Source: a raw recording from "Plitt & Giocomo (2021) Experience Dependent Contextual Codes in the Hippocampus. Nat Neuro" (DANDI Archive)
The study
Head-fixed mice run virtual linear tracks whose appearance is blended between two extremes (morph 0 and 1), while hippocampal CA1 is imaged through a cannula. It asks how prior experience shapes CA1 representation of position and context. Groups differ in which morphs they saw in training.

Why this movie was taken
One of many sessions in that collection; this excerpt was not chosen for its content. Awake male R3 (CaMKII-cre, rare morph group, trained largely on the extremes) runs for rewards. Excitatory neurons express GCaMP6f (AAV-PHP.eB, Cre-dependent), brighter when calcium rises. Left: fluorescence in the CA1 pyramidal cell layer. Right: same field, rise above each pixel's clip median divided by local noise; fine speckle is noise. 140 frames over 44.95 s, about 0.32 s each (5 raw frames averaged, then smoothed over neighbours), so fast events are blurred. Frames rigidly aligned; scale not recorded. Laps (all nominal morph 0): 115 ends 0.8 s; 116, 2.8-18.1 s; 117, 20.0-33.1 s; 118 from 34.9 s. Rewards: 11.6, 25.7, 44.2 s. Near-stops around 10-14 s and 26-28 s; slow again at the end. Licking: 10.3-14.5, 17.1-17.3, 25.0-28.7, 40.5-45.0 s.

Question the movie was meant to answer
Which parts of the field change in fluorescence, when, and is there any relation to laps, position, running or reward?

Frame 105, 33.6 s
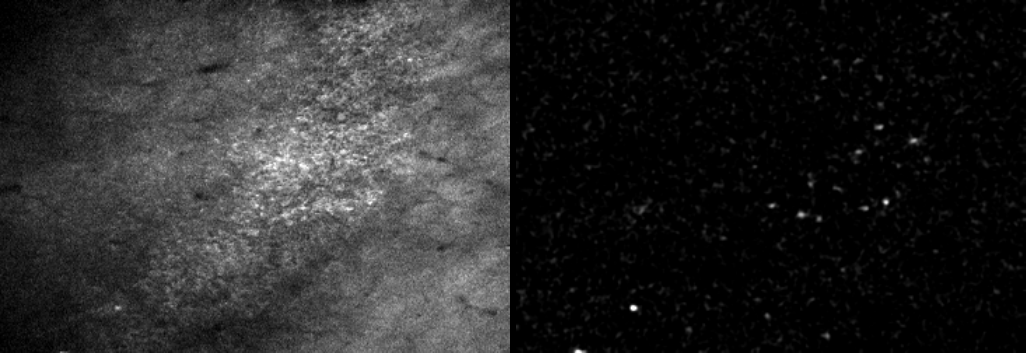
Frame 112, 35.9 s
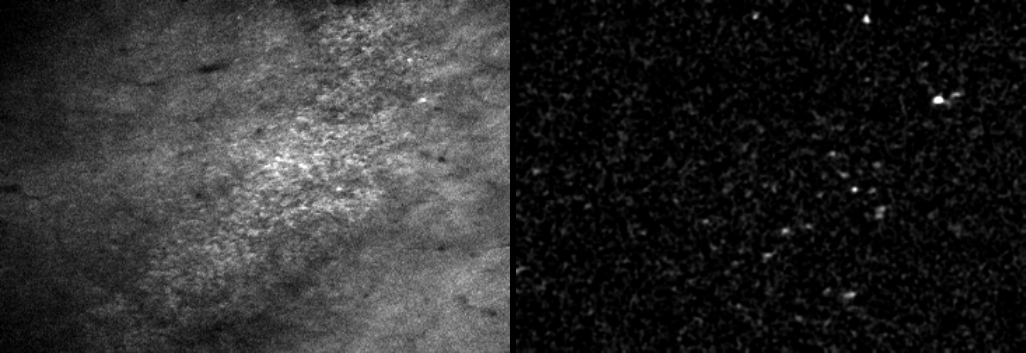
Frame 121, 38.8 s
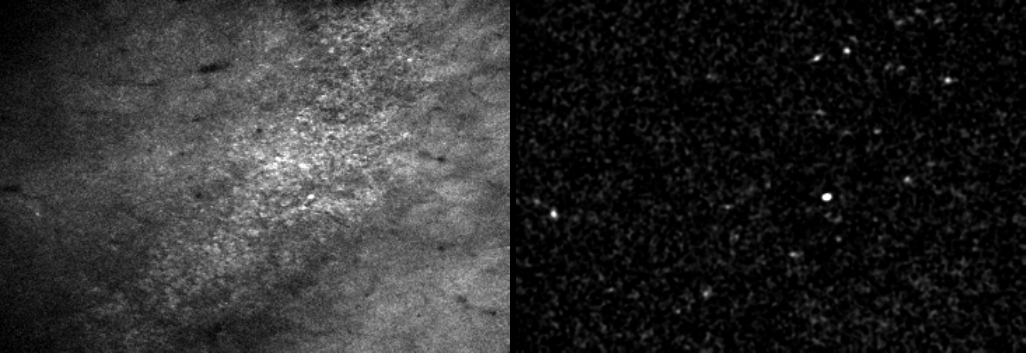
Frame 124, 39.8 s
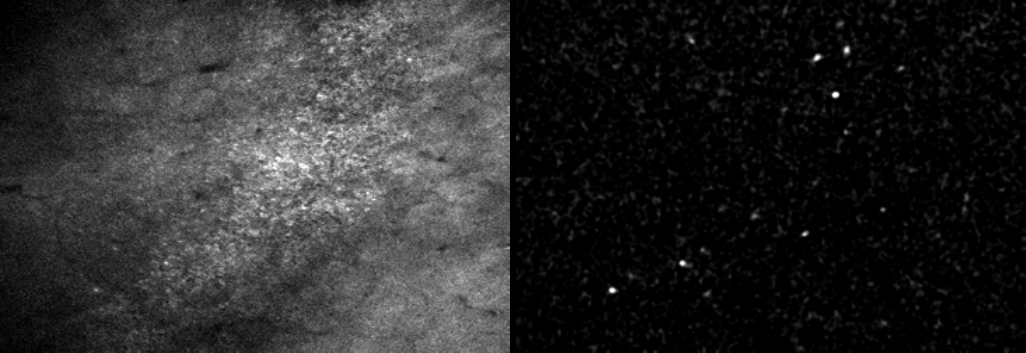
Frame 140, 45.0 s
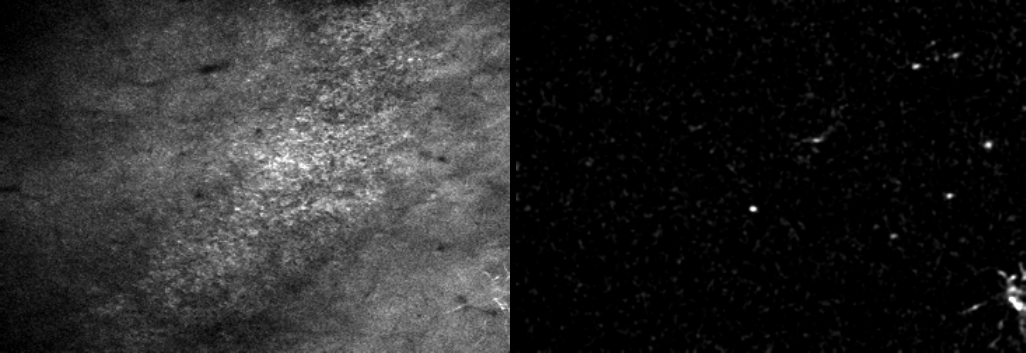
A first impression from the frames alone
A whole branched arbor lights together just after reward and is still brightening as the clip ends. Seen: a multi-branched structure, absent at 44.0 s, appears at 44.3 s and dominates at 45.0 s, when it is clear in raw fluorescence. It is far larger than any soma transient in the clip. Reward is at 44.2 s. Knowledge: a dendritic plateau or burst can fill a pyramidal cell's branches with calcium, and CA1 plateaus can create new place fields. Astrocytes also show arbor-wide calcium rises, but this indicator is meant for excitatory neurons. Inference: either a global dendritic event in one neuron or off-target glial expression. The continuing rise over about 0.7 s and the vessel nearby keep glia plausible. The reward link rests on one event.

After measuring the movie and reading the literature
One branched cell lights up as clip ends
In the last second of the clip one large branched cell at the edge of the picture, more likely a neuron than a glial cell, brightens across its visible branches at about the same time, just after one of three water rewards, and the clip ends before the signal peaks.

What could not be tested comes first. The clip ends before the signal peaks, so the decay, which best separates a neuron from a glial cell, is missing. There is no z-stack, no staining and no later lap, so neither cell type nor any later place field can be established here.

What is seen is one event. In the last second a branched structure lights up at the right edge of the field, outside the band of cell bodies, in raw fluorescence as well as in the processed panel. It is the only cluster of 200 pixels or more in this clip, at 578 pixels. The strongest pixels never exceeded 2 noise units before frame 135 and reach 17.5 at the end, with the surround flat. The image neither shifts nor defocuses. Averaging and smoothing can turn a sharp onset into a ramp but cannot draw branches; stopping the excerpt here makes the rise look endless.

My first timing test favoured synchronous branches by the way it chose them, so I repeated it. Five of five distance shells had reached 41 to 52% of their final level at frame 138, with no trend from centre to tip. Five of six separate pieces fit zero lag; one small piece was 0.26 s late, just outside its 10-90% range. Injected delays of 0.6 and 1 s were recovered, but 0.3 s is poorly resolved in small pieces, and unsubtracted small boxes scattered from 0.17 to 0.96. The first reader's continuing rise is not a sign of glia: 197 cell-body events with the same blur also take a median of three frames to peak.

I infer a neuron, about 67%, filling its in-plane dendrites. A slow glial wave should have lagged by about a second over 50 to 87 micrometres, and the reach is large for an astrocyte, but both steps borrow a 0.7 mm field from the group's later paper. An astrocyte stays at about 27%: the core is bushy, no soma is resolved, two of six pieces lie near a vessel, and this capsid labels scattered astrocytes (PMC12755318).

The reward link is untested. The event follows one of three rewards, and the same pixels were silent after the other two. A weak signal at frame 137, probably smoothing, leaves a start just before reward possible. No cluster this large appears in 0 of 5 other movies' favour: none of the five has one of 500 pixels, though three have one of 200 or more, mostly in mouse F5.

The nearest opened paper, PMC13475495, describes whole-arbor events in CA3, often at reward zones but not above chance. What remains new is one truncated CA1 example. The source paper could not be opened. The raw recording continues for 560 frames, about 36 s, and would show the decay.

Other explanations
(1) Off-target astrocyte, about 27%. For: star-like shape, near-vessel process, arousal around reward; scattered astrocytes are labelled after retro-orbital PHP.eB Cre-dependent cargo even in Cre-negative mice (PMC12755318). Against: no centre-to-tip lag in 5 of 5 shells, extent if the scale holds, soma-like rise. Not excluded: a near-synchronous glial rise is possible and the decay is missing.
(2) Several overlapping cells or fibres, about 3%. Against: branches converge and share one time course.
(3) Focus shift or registration error, about 1%. Against; only this spot changes.
(4) Averaging, projection, smoothing or excerpting, about 2% for the existence of the event. There is no projection: one plane, right panel is rise over clip median. Averaging 5 raw frames and 1-2-1 smoothing can blur a spike-like onset into a ramp and hide lags below about 0.3 s in small branches, and they make frames 139 and 140 alike. They cannot create the branches, which are in raw fluorescence from frame 138. The cut at frame 140 does create the impression of an unending rise.
Reward-driven or coincidental: cannot tell (1 of 3 rewards, chosen after the fact; mouse already licking since 40.5 s and slowing). Two smaller things, also noticed afterwards and not a test: spots at the upper right edge at frames 83-85, after the 25.7 s reward, and a thin process near x 300, y 140 by frame 140, z 4.2.

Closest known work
Nearest: PMC13475495 (opened): whole-arbor plateau-like calcium events in CA3 pyramidal cells of mice in virtual corridors (68 events in 17 cells; dendrite half-width about 2.4 s), frequently seen at the start of the reward zone but not above chance (P = 0.572), tending to low speed (P = 0.055), 3 of 63 followed by a new place field. Same: arbor-wide event, slow running, near reward. Differs: CA3, identified cells, full decay. Left as new: only one truncated example in CA1, cell type unknown; no new principle.
PMC6428725 (opened): CA1 oriens/alveus interneuron dendrites show transients synchronous with the soma, up to 100 um from it. Differs: identified interneurons, no reward.
PMC8893713 (opened): CA1 astrocyte calcium during virtual navigation. Same: region and task type. Differs: astrocytes targeted on purpose.
PMC12755318 (opened): off-target astrocytes and neurons with PHP.eB. Differs: no calcium imaging.
PMC12483510 (opened): large CA1 somatic transients often do not start place fields. Differs: somata only.
PMC12229899 (opened): used only for field size.

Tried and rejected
Focus or motion artefact. Slow rise as evidence for glia (somata rise over as many frames). Centre-to-tip spread of about 1 s (not found, positive control passes); shorter delays in small branches are not excluded. My first lag test is superseded because its branch choice favoured synchrony. A general reward response (0 of 2 other rewards). An equally large event in other movies (0 of 5). Saturation as the cause of apparent size (0.1% of pixels).

